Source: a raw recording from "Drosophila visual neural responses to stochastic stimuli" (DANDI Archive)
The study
The authors alter ion channel expression or block synapses in single cell types of the fly's motion-detection circuit, and image direction-selective T4 (light edges) and T5 (dark edges) neurons to ask how the timing of their inputs sets the speed tuning of motion detection.

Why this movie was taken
It is one of many recordings, not chosen for its content. By its label (T4T5_GC6f_CT1) it is a genetic control: CT1 driver, no manipulation. A living female fly's optic lobe is imaged by two-photon microscopy (930 nm); T4 and T5 express GCaMP6f, brighter when calcium rises. Left: fluorescence, fixed contrast. Right: change from each pixel's 25th percentile in this clip (dF/F), about -44% (black) to +320% (white). The clip is the first 780 of 12762 raw frames, 4 averaged per movie frame, about 0.31 s apart, 0 to 59.69 s at the stated 13 Hz (a header says 3 Hz, taken as an error). Visual stimuli were used in the session, but what was shown when is not stored. Frames appear already motion-corrected, so black margins and jumps can occur; stripes or uniform flicker are probably stray stimulus light. Lightly smoothed; bleaching not corrected; no scale; orientation uncertain.

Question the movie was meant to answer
When and where does calcium change in T4 and T5 neurons of a control fly during a visual stimulus session?

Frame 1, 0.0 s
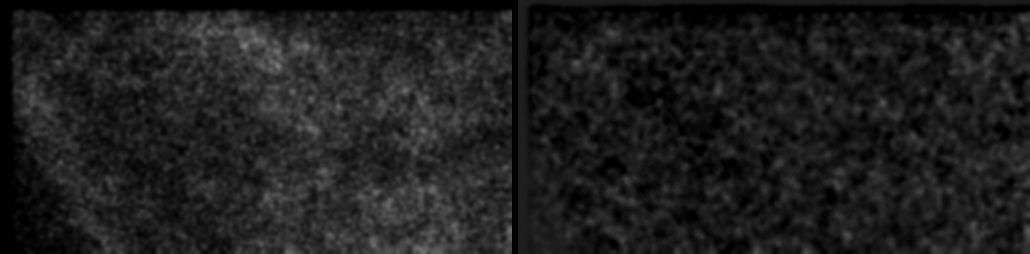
T4 and T5 neurons are at or near resting calcium as the clip opens. GCaMP6f outlines them only dimly, and the dF/F map shows fine, scattered speckle of the kind photon noise gives, with no terminal or layer standing out.

T4 dendrites sit in medulla layer 10 and T5 dendrites in the first layer of the lobula. Both send axons to the lobula plate, where four layers each receive cells tuned to one of four motion directions. The curved, slightly brighter bands and the broader hazy patches are probably these dendritic layers and terminal fields, but with uncertain orientation I cannot assign them.

From other work, each dendrite compares columnar inputs of different speed from neighbouring points in space, such as Mi1, Tm3, Mi4 and Mi9 for T4 and Tm1, Tm2, Tm4 and Tm9 for T5. CT1, one large inhibitory cell per optic lobe, contacts both dendrite types through nearly independent local terminals. Motion in the preferred direction depolarises the cell, and calcium enters.

The study asks how input timing sets speed tuning. Here CT1 should be intact, so this recording provides the normal reference. Because stimulus timing is not stored, quiet now could mean no motion, or motion these cells do not prefer.

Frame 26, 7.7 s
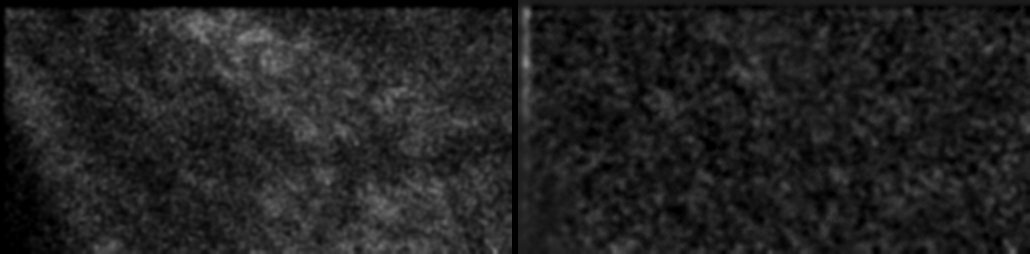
T4 and T5 stay mostly near baseline calcium through these 7.7 s, with no layer or terminal field brightening and holding. The best candidate for a response comes at 0.6 s, when a compact patch of the upper labelled band rises in both fluorescence and dF/F, to about 50% above its baseline; it is weaker at 0.9 s and gone by 1.2 s. A smaller rise in nearly the same place at 4.9 s lasts one frame. Such brief, local rises would fit a few columns being driven, since GCaMP6f decays within several hundred milliseconds, but bright label shifting slightly into focus could look the same.

A narrow streak at about 1.2 s along the edge of a labelled patch has dark flanks. Its paired gain and loss is better explained by the living brain moving, carrying bright neuropil over dimmer tissue, perhaps through muscle contraction. The upper band's slower changes, weaker at 6.5 s and stronger now, also fit small movements through the focal plane more than synaptic drive.

In other recordings, T4 and T5 respond weakly to static scenes and strongly to motion in their preferred direction. Probably little effective motion has yet reached these cells' receptive fields.

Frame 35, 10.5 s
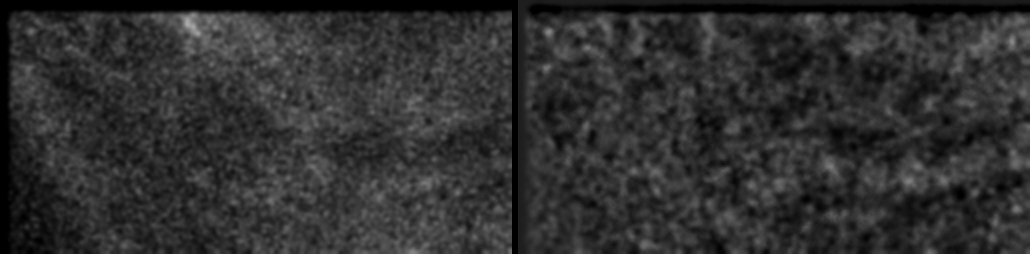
Small groups of T4/T5 processes now produce brief calcium rises, while most of the population stays near baseline. At 8.3 s a compact cluster where the upper labelled band meets the field margin brightens in fluorescence and dF/F, together with weaker patches on the inner band and farther off. The cluster dips at 8.6 s, is raised again at 8.9 and 9.2 s, has lost about half its rise by 9.5 s and fades further to 10.5 s. At 9.2 to 9.5 s a faint spot also appears at the inner end of the upper band. A rise held for about a second suggests repeated drive to a few columns, since each T4 or T5 cell sees only a small patch of space, and the gradual fade fits calcium clearance. Processes slipping through the focal plane may add to the dip.

A patch near the opposite edge at 8.6 s is striped, and a short process at 9.8 s is faint; neither is secure. Bands of gain and loss side by side at 8.9 and 10.5 s mark movement of the brain.

The layers also look hazier by 10.5 s because the background has begun to climb, equally in the unlabelled space outside the tissue. That is stray light, probably from a brightening display, and not population-wide calcium entry.

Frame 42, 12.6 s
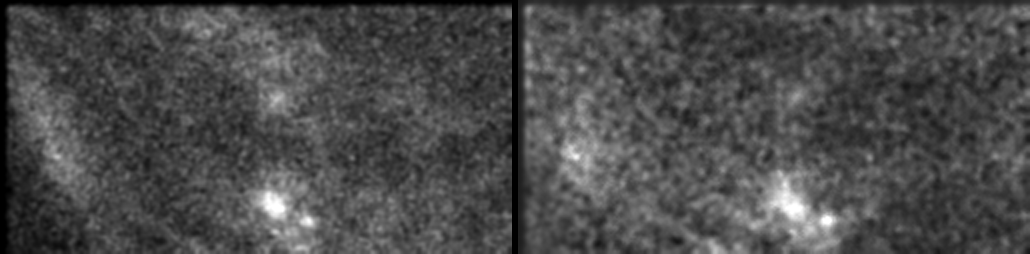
T4/T5 neurons now show their first strong calcium response, and it travels. A patch on an inner labelled band rises at 11.7 s and holds at 12.0 s. By 12.3 s it has faded and weaker activity lies farther along the same band, and by 12.6 s two compact spots farther still are strongly raised. The outer curved band and a spot on the upper band rise at 12.6 s as well.

These neuropils are retinotopic, so an edge crossing the eye would drive neighbouring columns in turn, and the ordered steps along one band fit that well; separate local stimuli could look the same. Near-simultaneous spots in separate bands could be dendrites and terminals serving similar visual space. The first patch loses most of its signal within 0.3 s. A related sensor halves in about 0.28 s in fly visual neurons (PMC10060165), so some focal shift probably hastens that fall.

Meanwhile the whole background climbs steeply, by much the same amount inside labelled layers and in unlabelled space. Calcium cannot raise signal where there is no GCaMP, so this is stray light, probably a display growing brighter. Cells that respond as light increases would be T4, but cell type and preferred direction cannot be assigned here.

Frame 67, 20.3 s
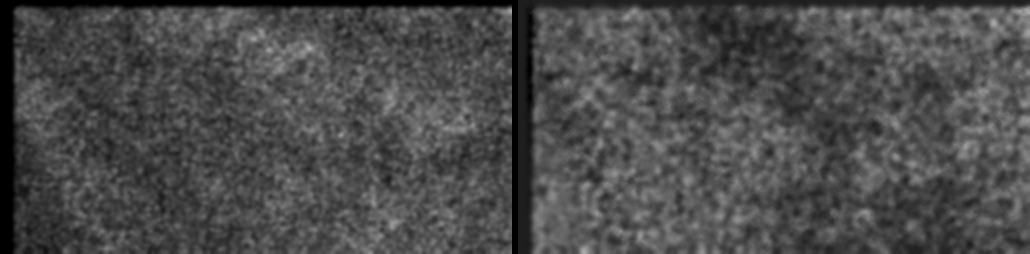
T4/T5 activity continues along its path, peaks again and then stops. At 12.9 and 13.2 s the strong signal has moved on from the 12.6 s spots to a broad cluster at the lower field edge, as drive to successive columns would produce, and a small separate patch on the far side of the upper band rises too. The earlier spots lose more than half their rise by 12.9 s and most of it by 13.2 s. The outer band fades over the same second, and the edge cluster drops sharply by 13.5 s and is near baseline by 13.8 s. These falls fit calcium being pumped out and GCaMP6f releasing it, with a focal shift probably adding at 13.5 s, when the brain moves.

From 13.8 to 20.3 s no column or layer rises and holds. The background stays on a bright plateau that also fills the unlabelled space, so the display is probably bright and steady. This added light washes out the bands. It also raises dF/F least where resting label is strongest, so the upper band looks like a darker strip although it lies about 35% above its own baseline, against about 70% elsewhere. It shows neither inhibition nor lost tissue.

T4 and T5 respond weakly to static scenes, which would explain the silence. The noisier background could still hide weak responses.

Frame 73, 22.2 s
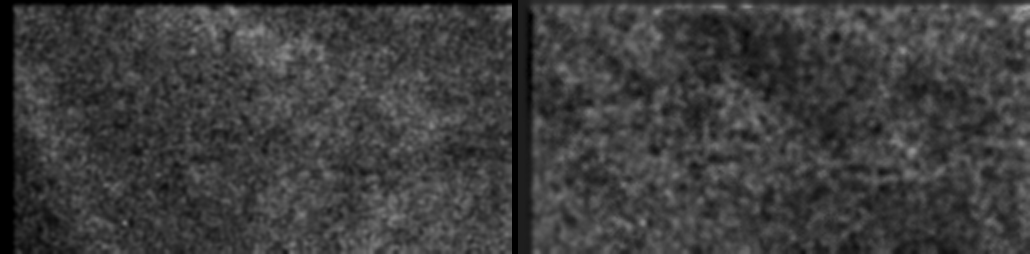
T4 and T5 remain near baseline calcium from 20.3 to 22.2 s, with no column, layer or terminal field rising and holding. A small spot beside the upper band at 20.9 s, a short oblique streak at 21.5 s, and a spot and thin streaks at 22.2 s each appear in only one frame and are no stronger evidence than noise or slight tissue movement.

What changes is the light reaching the detector. The bright plateau begins to fall at about 21 s, and by 22.2 s roughly a third of it is gone, in unlabelled space as well as in the neuropil. A display growing darker would do this; a calcium change would stay within labelled cells. The strip along the upper band remains above its own baseline and only looks dark because the same stray light is a smaller fraction of its stronger resting label.

In other work, T5 cells respond to moving dark edges and T4 cells to light ones (PMC7069908). If the dimming comes from a dark edge moving across the display, it has probably not yet reached the columns in this plane, or moves in a direction they do not prefer. Weak responses could be lost in the noise.

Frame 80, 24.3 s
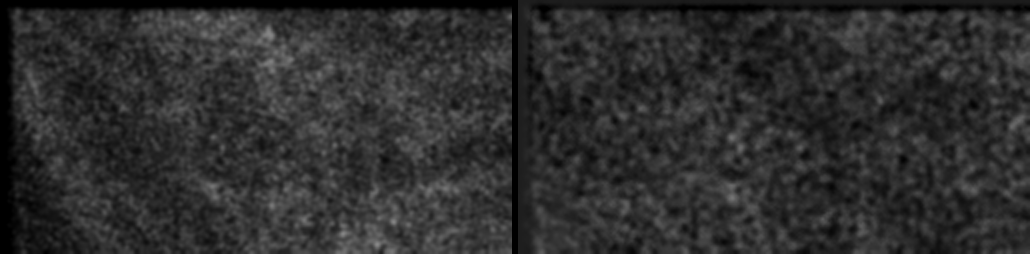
T4 and T5 stay near baseline calcium from 22.2 to 24.3 s: no column, layer or terminal field brightens and holds. A faint patch on the inner band at 24.3 s is barely above the noise.

The stray light keeps falling, to about a third of its plateau by 24.3 s, in labelled and unlabelled space alike, so the display is probably still darkening. As it fades, the curved outer band and the upper band stand out more crisply and the darker strip along the upper band weakens in dF/F. Both follow from losing the added light and need no change in focus or inhibition.

The brain also moves. It slides sideways between 22.8 and 23.7 s and has moved back by 24.3 s. The strong dF/F strip at the field's margin lasts only while it is displaced, so it marks tissue entering a normally empty edge, not calcium entry. Muscle contraction or a leg or proboscis movement could produce such a shift.

The cells still seem to lack effective preferred-direction motion, though weak responses could be missed.

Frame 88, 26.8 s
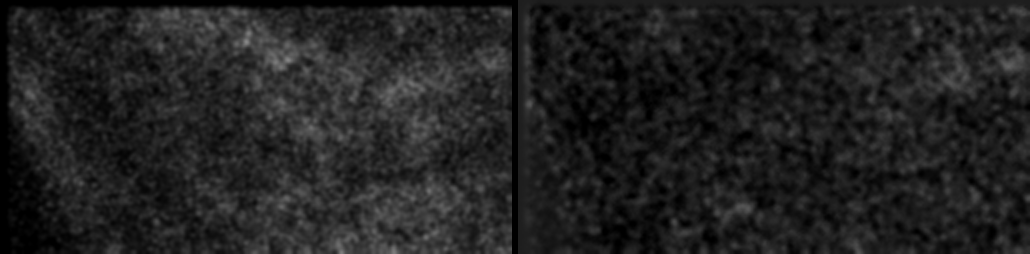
T4/T5 neurons produce their clearest calcium response since 12.6 s, again local, brief and travelling along the inner band. At 24.6 s a compact, branched cluster brightens in both fluorescence and dF/F, from near baseline at 24.3 s. At 24.9 s the strongest signal has moved farther along, to the lower field edge, as the first cluster begins to fade. By 25.2 s the first cluster is near baseline and the signal lies farther along still, cut off by the edge; only a weak trace remains at 25.5 s.

The brain shifts slightly by 25.2 s, but the active sites lie much farther apart than that shift, so one bright structure being carried along is unlikely. Neighbouring columns were probably driven in turn, in the same order along the band as at 11.7 to 13.2 s, as a moving edge would do across this retinotopic map. The falls of half or more per frame fit brief drive followed by calcium clearance.

This time the response comes in the last part of the stray light's fall, which is almost complete by 25.5 s. A dark edge acting on T5 cells would fit, but this is a guess.

Faint patches at 26.8 s, in the field's far upper part and near the first cluster, are only candidates. Most cells stay near baseline.

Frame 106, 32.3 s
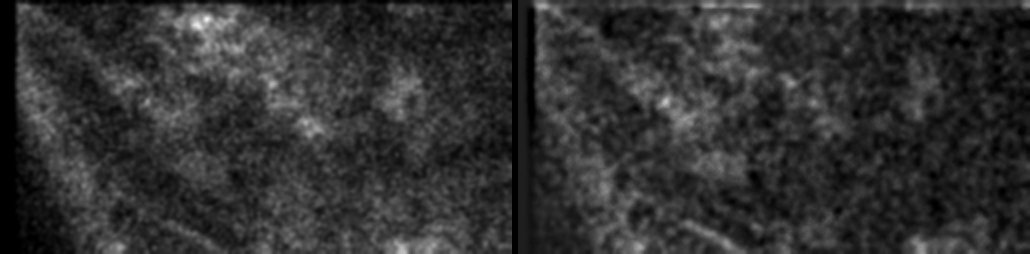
T4/T5 neurons now shift from isolated brief responses to more widespread, repeated activity, although the display is probably dark: the background stays low and nearly constant throughout. After a faint rise in the upper band at 27.7 s, processes on the inner band brighten at 28.6 s, together with a compact spot in a separate patch of neuropil. Activity peaks at 29.2 s, when that spot, the inner band, the upper band and the cluster at the upper margin are all raised. By 30.2 s the spot has faded. At 30.5 s the strongest inner-band signal lies farther along, and at 31.4 s a patch of the outer curved band stands out as the inner band weakens. By 32.3 s all three bands are raised again.

Successive peaks in different places fit different columns being driven in turn, probably by motion over a larger part of the visual field; local stimuli in sequence remain possible. Light on a part of the display that reaches the eye but hardly reaches the detector could be responsible, or dark features that change total light little. Spontaneous activity cannot be excluded.

The brain moves as well, so some of the gain may be labelled tissue entering focus. The thin oblique process and bright upper margin at 32.3 s are especially suspect.

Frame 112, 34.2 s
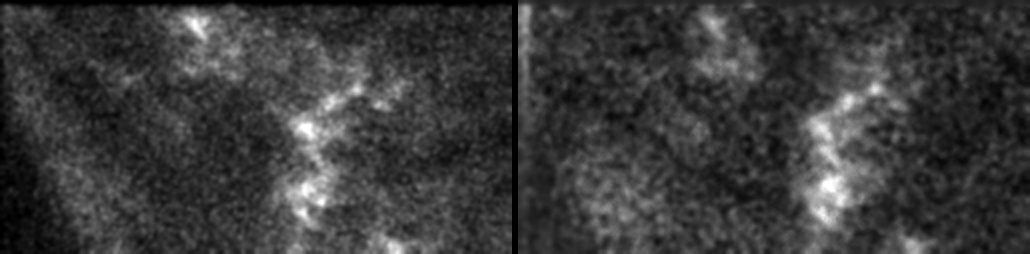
T4/T5 activity now concentrates in a branched arbor at the inner end of the upper band and in a cluster at the upper margin, the strongest and longest-lasting responses so far. The arbor is clearly raised by 32.6 s, reaches a plateau by 32.9 s and holds it in the same place through 33.8 s. The upper-margin cluster is raised throughout, and another cluster at the lower field edge joins from 32.3 to 33.5 s. Holding for over a second, across several GCaMP6f decay times, suggests repeated or sustained calcium entry rather than one brief event.

By 34.2 s the arbor's signal abruptly becomes a long, beaded chain with a second strong cluster farther along, while the first remains raised. Neighbouring columns, or other parts of the same cells, were probably recruited, as continuing motion across the retinotopic map could do. The brain slides sideways over this second and the outer band blurs, so some of the chain may have entered focus.

The raised signal in the outer and inner bands at 32.3 s fades gradually, over more than a second, and a diffuse patch returns near the outer band at 34.2 s. Slow waning of drive would look like this, as would drift out of focus. Stray light begins to rise again at about 34 s, so the display is probably starting to brighten.

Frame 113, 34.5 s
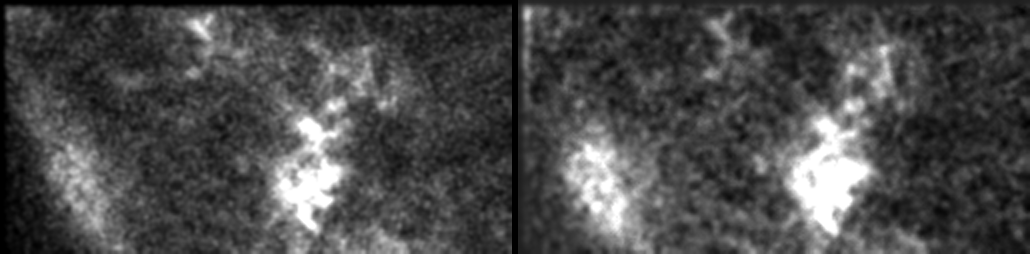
T4/T5 neurons now respond strongly in two separate neuropil regions at once, the largest calcium rise so far. Within about 0.3 s the cluster at the lower end of the beaded chain swells into a broad patch beyond the top of the dF/F scale, about doubling its rise. The outer curved band, only diffusely raised at 34.2 s, now holds a group of compact bright spots. Both gains appear in fluorescence, on structures that have barely moved, and exceed by far the small increase in stray light, so calcium entry explains them better than sideways motion, though focus may add something. The faint outer-band patch at 34.2 s was therefore probably the start of this response.

The spots could be individual arbors or columns. Joint activation fits dendrites and terminals serving similar visual space, or motion driving several columns together; cell type stays unknown.

The chain's upper stretch stays active and even strengthens a little, while the cluster by the upper margin weakens by about a fifth. Drive therefore seems to be recruiting new columns before it leaves most of the earlier ones, with calcium beginning to clear at the margin, although a focal shift could contribute.

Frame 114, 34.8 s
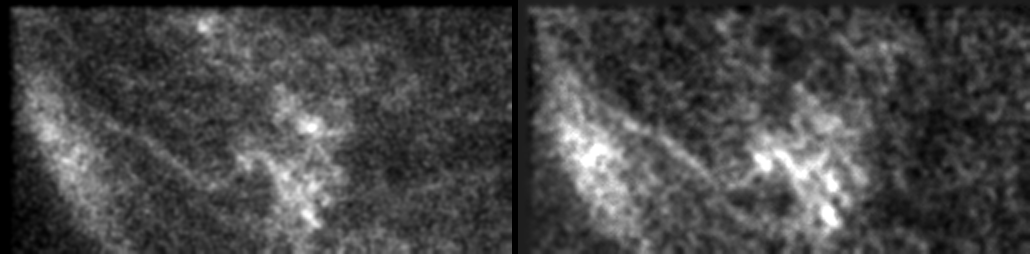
T4/T5 calcium begins to fall in the branched region while the outer curved band stays at its peak. Within about 0.3 s the broad patch beyond the dF/F scale loses a little under half its rise, and the arbor above it about a third, leaving branches and compact spots that are still strongly raised. That pace is plausible for the sensor: jGCaMP7f, a related indicator, halves in about 0.28 s in fly visual neurons (PMC10060165). The exposed branching differs in shape from the patch, so some change of focal plane is likely as well.

The outer curved band is as raised as before, and its activity now extends along the band toward the upper margin, into a stretch that was only weakly raised at 34.5 s. Drive spreading to neighbouring columns would look like this, though a small shift of the brain may add to it.

A thin oblique process now runs from near this band toward the branched cluster, much like the suspect one at 32.3 s. Its appearance along its length at once could mean calcium entering a whole fibre or tissue entering focus. It could be a T4/T5 axon or bundle linking neuropils, though its identity is unknown.

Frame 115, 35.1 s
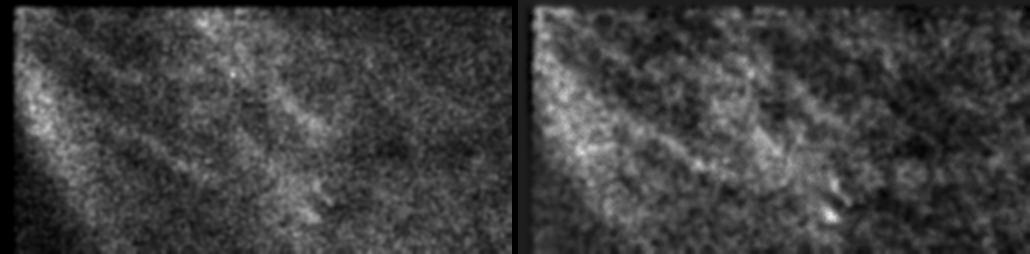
T4/T5 calcium is now falling in the branched region and in part of the outer band. Two compact spots at the lower end of the branched set give good evidence: they stay almost exactly in place from 34.8 to 35.1 s while losing roughly half their brightness, and remain the most strongly raised sites there. The neighbouring branches and the arbor above lose somewhat more than half, leaving diffuse signal and faint oblique streaks. Falls of this size within 0.3 s are close to what the sensor's decay allows once drive weakens and calcium is pumped out, and a small focal change probably adds to the branches' loss.

In the outer curved band, the stretch that responded first at 34.5 s halves, while the stretch nearer the upper margin stays as raised as at 34.8 s. Drive therefore probably ended earlier in one part of the band than in the next, as it would if motion moved across neighbouring columns.

The thin oblique process persists, weaker, along much the same path, which supports a real fibre or bundle rather than a passing motion streak. The added stray light smooths the fainter label. Motion drive to most of these columns has probably eased, but the outer band's rise shows no full return to baseline.

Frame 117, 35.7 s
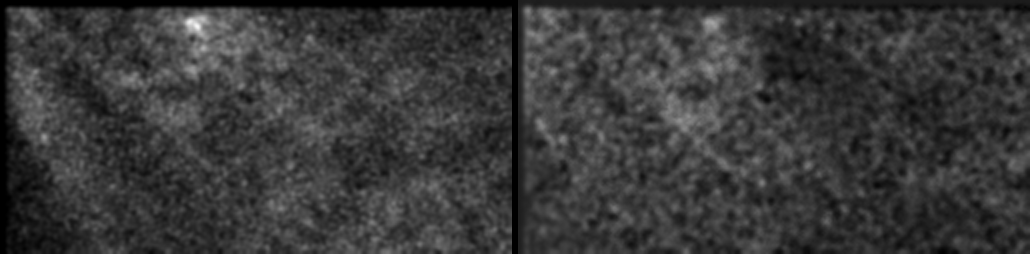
T4/T5 activity rises strongly but briefly near the upper margin while the earlier responding regions die away. At 35.4 s a compact cluster and the short branches below it brighten in fluorescence and dF/F, about as strongly as at 33 s, with a weaker patch nearer the outer band. By 35.7 s the cluster has lost about a third of its rise and the branches more, but its core remains clearly raised in both panels. A brief second drive to these columns fits, after they had dimmed at 34.8 and 35.1 s; the core's strong resting label coming back into focus may contribute.

The outer band's rise is not gone. It falls by roughly a third to a half with each 0.3 s, from 34.8 to 35.7 s in its first-active stretch and from 35.1 s in the stretch nearer the upper margin. Such a smooth, steady decline in a stationary structure is what calcium clearance and GCaMP6f unbinding should produce once drive ends, and it is the cleanest decay so far. The two lower spots vanish faster, so they probably also left focus.

The upper band's far stretch is back near its own baseline, looking dark only beside a field raised by stray light. A faint oblique process at 35.7 s runs more steeply than the earlier one, so it may be a different fibre.

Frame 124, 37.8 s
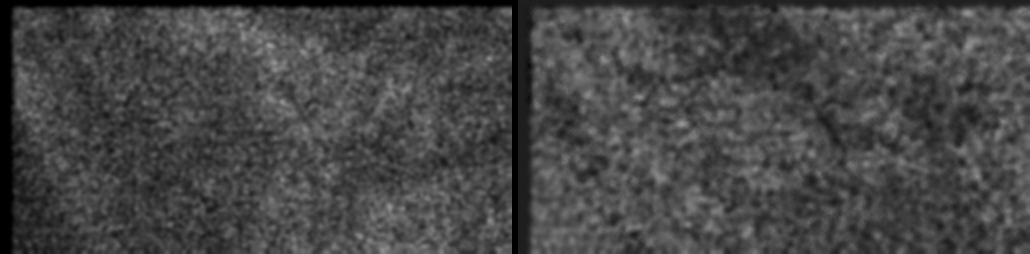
T4/T5 neurons return to near-baseline calcium after the burst of activity that began around 28 s. The upper-margin cluster falls by roughly 40% by 36.0 s and is close to baseline by 36.3 s, while the last of the outer band's rise also fades, both at a pace that calcium clearance and GCaMP6f unbinding could set. The slowest part is a diffuse patch below the upper-margin cluster. It stays in nearly the same place, weakly raised in dF/F and faintly visible in fluorescence, from 35.7 to 36.6 s, then is gone by 36.9 s, although defocused label could look similar. The oblique process disappears by 36.0 s.

From 36.9 s the stray light climbs steeply, to about 90% of its earlier plateau by 37.8 s, in unlabelled space as well. The display has probably become bright again. The added light makes the labelled bands hazy, and the darker strip along the upper band returns in dF/F for the same reason as before: it is above its own baseline, but its strong resting label makes the same offset a smaller fraction.

No new column or layer brightens and holds. Effective motion has probably stopped for these cells, but weak responses could be hidden by the brighter background.

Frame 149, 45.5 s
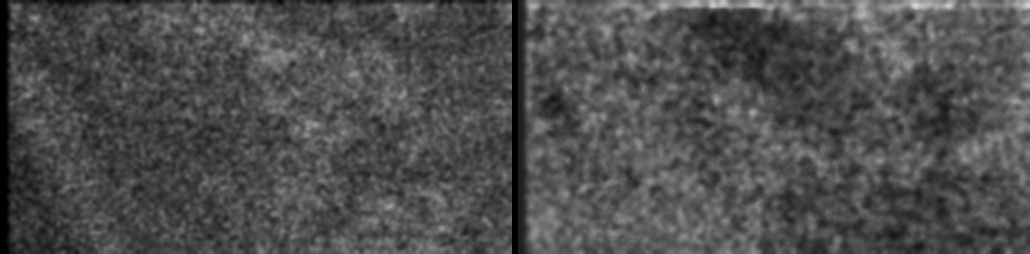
A local group of T4/T5 processes at the field's edge, on the side opposite the outer curved band, goes through a slow calcium rise and fall. It begins to rise at about 41 s, is strongest from 42.5 to 44.0 s, weakens from 44.3 s and is near the surrounding background by 45.5 s. Lasting over three seconds, it outlives a single GCaMP6f decay many times, which fits sustained or repeated drive to a few columns. The brain is displaced from 40.3 s onward, marked by the bright upper margin, but stays so after the patch fades, so sideways motion alone explains it poorly; a change of focus remains possible.

Compact spots beyond the inner end of the upper band brighten too, one at 41.8 and 42.5 s and another from 42.5 to 44.0 s. Their dF/F is muted because stray light has raised the whole field. Faint branched processes at 40.3 to 41.2 s are weaker candidates.

The stray light is on its bright plateau throughout, so these slow responses come while the display is probably steady, unlike the brief travelling ones; small local motion or spontaneous activity could drive them. The strip along the upper band again lies above its own baseline and is not inhibited. Most cells remain near baseline.

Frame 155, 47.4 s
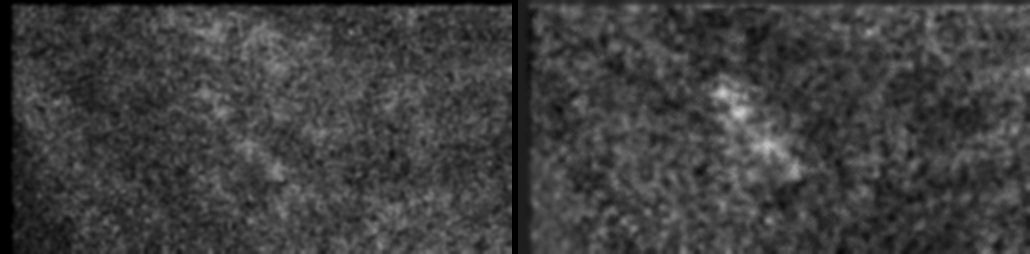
T4/T5 neurons become locally active again as the stray light starts to fall, with raised calcium appearing at successive sites. From near baseline at 46.2 s, a loose chain of processes, including one on the lower field edge, is raised at 46.5 s. By 46.8 s a compact branched set on the inner band brightens in both fluorescence and dF/F, and it has lost about half its rise by 47.1 s. At 47.4 s an oblique row of clusters, lying between that site and the upper band, becomes the most extensive signal.

The brain shifts slightly from 46.8 s, but much less than the distance between these sites, so sideways motion of one bright structure explains this poorly. Neighbouring columns were probably driven in turn. The order is opposite to that at 24.6 to 25.2 s: activity now runs from the lower edge inward, toward the upper margin. An edge moving the opposite way across this retinotopic map would do that, though separate local stimuli remain possible.

The background has lost about a third of its plateau by 47.4 s, in unlabelled space too, so the display is probably dimming. This loss of added light sharpens the bands and weakens the darker strip along the upper band, without any change in inhibition. A spot at 45.8 s lasts one frame and is insecure.

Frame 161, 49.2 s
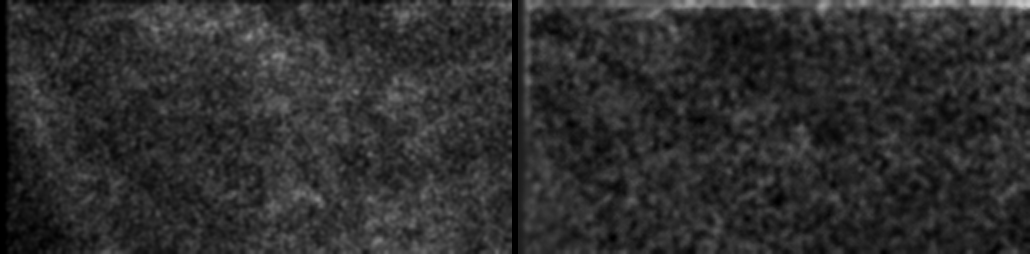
T4/T5 neurons lose the oblique row of raised calcium and settle back to baseline. The clusters drop by about two thirds by 47.7 s, within about 0.3 s, and are near baseline by 48.0 s. That is somewhat faster than the sensor's usual halving in about that time, and the brain shifts between these frames, so processes probably also left focus.

At 47.7 s a different group of processes, at the end of the upper band near the margin, brightens in fluorescence and stands well above the surrounding field in dF/F. It keeps most of its rise at 48.0 s and is near baseline by 48.3 s. Activity has thus reached the upper margin after starting at the lower edge at 46.5 s, which continues the earlier order of sites and makes brief drive to further columns plausible; resting label moving into focus could contribute. A thin process in the neuropil beyond the row's lower end is faintly visible from 48.3 to 49.2 s and is insecure.

By 49.2 s dF/F has dimmed almost everywhere because the stray light has fallen to about a quarter of its plateau, in unlabelled space as well. The display is probably nearly dark again. The brighter upper margin from 48.0 s marks displaced tissue. Effective motion has probably passed or stopped for these cells.

